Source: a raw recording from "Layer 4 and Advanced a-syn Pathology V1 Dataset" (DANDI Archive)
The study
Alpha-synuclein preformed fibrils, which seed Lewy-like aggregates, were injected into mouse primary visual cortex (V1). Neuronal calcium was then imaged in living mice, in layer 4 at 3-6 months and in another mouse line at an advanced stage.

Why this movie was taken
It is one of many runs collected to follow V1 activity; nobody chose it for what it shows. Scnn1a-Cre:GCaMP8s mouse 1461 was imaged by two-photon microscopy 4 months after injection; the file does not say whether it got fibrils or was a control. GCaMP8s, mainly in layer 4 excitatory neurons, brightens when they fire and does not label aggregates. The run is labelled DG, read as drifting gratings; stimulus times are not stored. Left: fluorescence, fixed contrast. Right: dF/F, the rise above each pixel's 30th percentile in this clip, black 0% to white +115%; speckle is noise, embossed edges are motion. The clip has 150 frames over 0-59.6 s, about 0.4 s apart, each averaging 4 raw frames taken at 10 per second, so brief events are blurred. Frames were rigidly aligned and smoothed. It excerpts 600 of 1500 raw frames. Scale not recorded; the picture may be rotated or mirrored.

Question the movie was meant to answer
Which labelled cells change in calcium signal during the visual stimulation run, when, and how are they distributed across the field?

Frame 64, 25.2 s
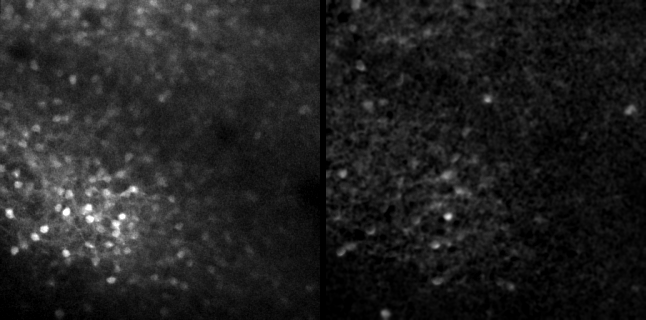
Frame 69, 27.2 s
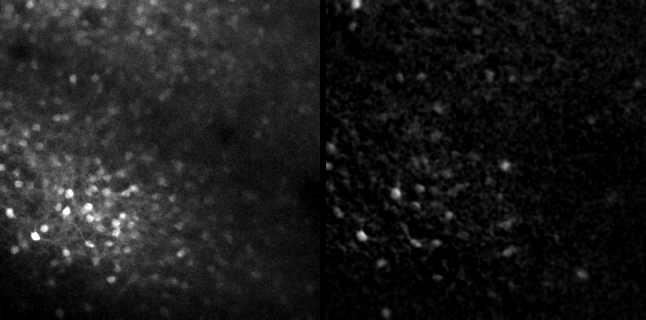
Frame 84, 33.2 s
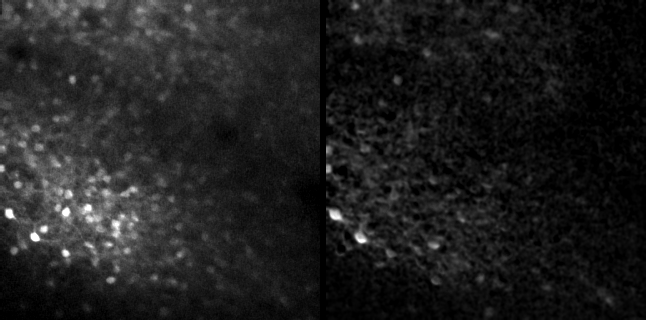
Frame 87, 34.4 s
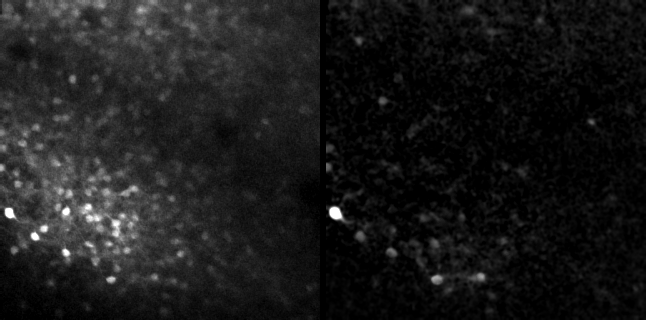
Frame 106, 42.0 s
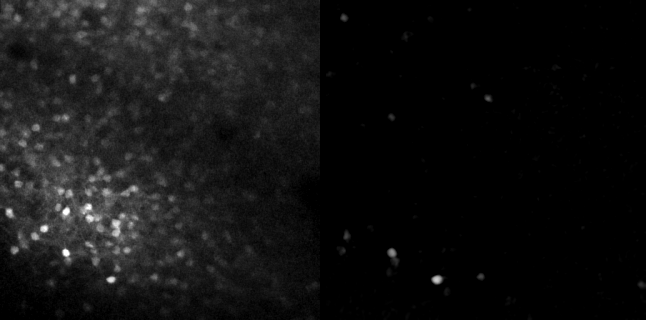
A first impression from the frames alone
The haze has a regional pattern that moves between surges and often surrounds the active ensemble. Seen: at 22.0 s a soft glow sits around the persistent mid-patch neuron, at 34.0-35.6 s it lies along the lower margin where new neurons are lighting, at 46.8 s it surrounds the lower-margin group, at 45.6 s it is clearest in the sparser tissue, and at 52.0 s it fills another part of the patch. Notes mostly treat haze as one field-wide signal. Inference: beneath the global swing there may be local neuropil domains, formed by axons and dendrites carrying the input or recurrent activity of the current ensemble. Blurred light from active cells just out of focus, or a tilted depth shift, could also do this.

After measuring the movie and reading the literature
Background glow brightens in shifting local patches
The faint glow between nerve cells in mouse visual cortex mostly rises and falls together, but small regions also brighten briefly at different times, only slightly more often near visibly active cells; whether the glow comes from fine nerve fibres or from blurred cells outside the focal plane is untested.

What cannot be tested comes first: there is no depth control, stimulus timing, full-rate data or injection status here, so where the glow comes from is inferred.

Between the labelled cell bodies lies a felt of fine processes that also carries GCaMP8s. The first reader saw its glow change place. I masked cell bodies, registered the frames, and removed the field-wide signal and measured motion. Most of the glow is shared: blocks 165-250 px apart correlate at 0.79, and 18.5% of variance is left without the common signal, 14.7% after motion. The remainder is reproduced by two interleaved pixel sets (map r 0.77, mismatched frames -0.09), which rules out pixel noise but not blur.

Four of nine named moments hold: the lower margin at 34.0 and 35.6 s, the sparse tissue at 45.6 s and the left upper patch at 52.0 s, each ranking 2nd-6th of 150. Any of four regions reaches that in 13% of frames. At 22.0, 25.2, 33.2, 34.4 and 46.8 s the named region does not stand out; three of these do after a plane and brightness pattern is removed, so they depend on the model.

Does it surround active cells? Weakly. Residual glow correlates at 0.12 with active-cell density at least 20 px away, above every time-shifted control, and likewise in five other movies. But 64% of 42 local peaks have an active neighbour against 51% by chance, no more than the null maximum, and only two of five other movies exceed theirs. The 52.0 s peak has none within 40 px. "Often surrounds" is not supported.

Halos of visible cells are not the main source: their sum explains at most 5.5% of residual variance and reaches half the height of 2 of 42 peaks (11 of 222 over six movies). Thin processes brighten at 34-36 s. I therefore favour axonal and dendritic calcium, about 60%. Unseen out-of-plane cells could also do it; soft blobs at 45.6 s point that way. Tilt or depth shift probably shapes broad gradients: plane and brightness take 40% of the residual, and 102 of 222 peaks fall to z 3 or below, though 31 of 42 main peaks survive. Averaging four frames blurs timing and could hide axial motion. Fixed domains, lead or lag, and any fibril effect are not shown.

The record does not discuss this, and no source paper was found. PMC5519560 already describes V1 neuropil as coherent, declining with distance and related to adjacent-cell tuning; what is left as new is a single-frame description in layer 4 GCaMP8s.

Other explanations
(1) Blur from out-of-plane active cells: about 25%, untested and not excluded. For: soft cell-like blobs in the 45.6 s patch. Against: only visible cells are excluded as the source.
(2) Depth shift or tilt as main cause: about 13%. For: plane plus log-brightness absorbs 40% of residual variance (30-52% elsewhere), leading PCs look like gradients, 11 of 42 main and 102 of 222 total peaks drop to z 3 or below. In rec_16239033 map strength follows frame step (r 0.34). Against: 31 of 42 main peaks and all four confirmed named patches (ranks 1, 2, 2, 1) survive; little relation to in-plane motion here. Axial motion has only a sharpness proxy.
(3) Noise, compression or averaging: about 2%.
(4) Fixed functional domains: not shown. First-half modes explain 43% of second-half variance, shifted/rotated modes at most 34%, but fixed brightness, noise and edges would help too.
(5) Fibril pathology: untestable.
PROCESSING: the movie is a single plane, not a depth projection. Averaging 4 frames blurs timing and motion and may shorten or merge events; it hides any lead or lag. The 8-bit video, smoothing and rigid alignment correlate nearby pixels over a few px, not 60-100 px. The right panel's percentile baseline depends on the excerpt; I recomputed from the left panel, though with a clip percentile too. None readily makes compact transient patches, but axial motion blurred into an average could.

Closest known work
Nearest: PMC5519560 (opened in parts), two-photon neuropil in mouse V1 layer 2/3 under gratings. Same: high coherence across the field that falls with distance (Fig. 4A caption); more heterogeneous in quiet wakefulness; direction information lost when patches are averaged over the field; neuropil and adjacent-cell tuning patterns spatially correlated in quiet wakefulness (Fig. 5C caption). Differs: layer, indicator, known stimuli, trial statistics instead of single-frame maps. Left as new: only the description of brief shifting patches in single frames of layer 4 GCaMP8s recordings from this study.
PMC6338468 (opened around key words): striatal cholinergic neuropil patterns read as collective spiking through arbors; other region, mostly endoscopic.
PMC8643497 (opened around 'neuropil'): alpha-synuclein cortex imaging; neuropil only as contamination.
PMC5823956 FISSA (not opened; abstract): out-of-focus neuropil and cells contaminate ROIs.

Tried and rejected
The first active-cell detector missed cells plainly bright at 34-36 s, so its local-event association was not relied on (16% of 32 peaks against 7%, p 0.06; other movies p 0.008 to 1.0); a per-frame blob detector that marks them replaced it. Positive local events outnumber negative in every movie, but only modestly in three: 32/6, 16/7, 11/5, 22/14, 29/7, 31/5. Lead/lag: inconsistent, dropped. Discrete domains: not established. Visible-cell halo as main cause: rejected. In-plane motion as main cause in the main movie: rejected. Stimulus locking and depth displacement: not testable.

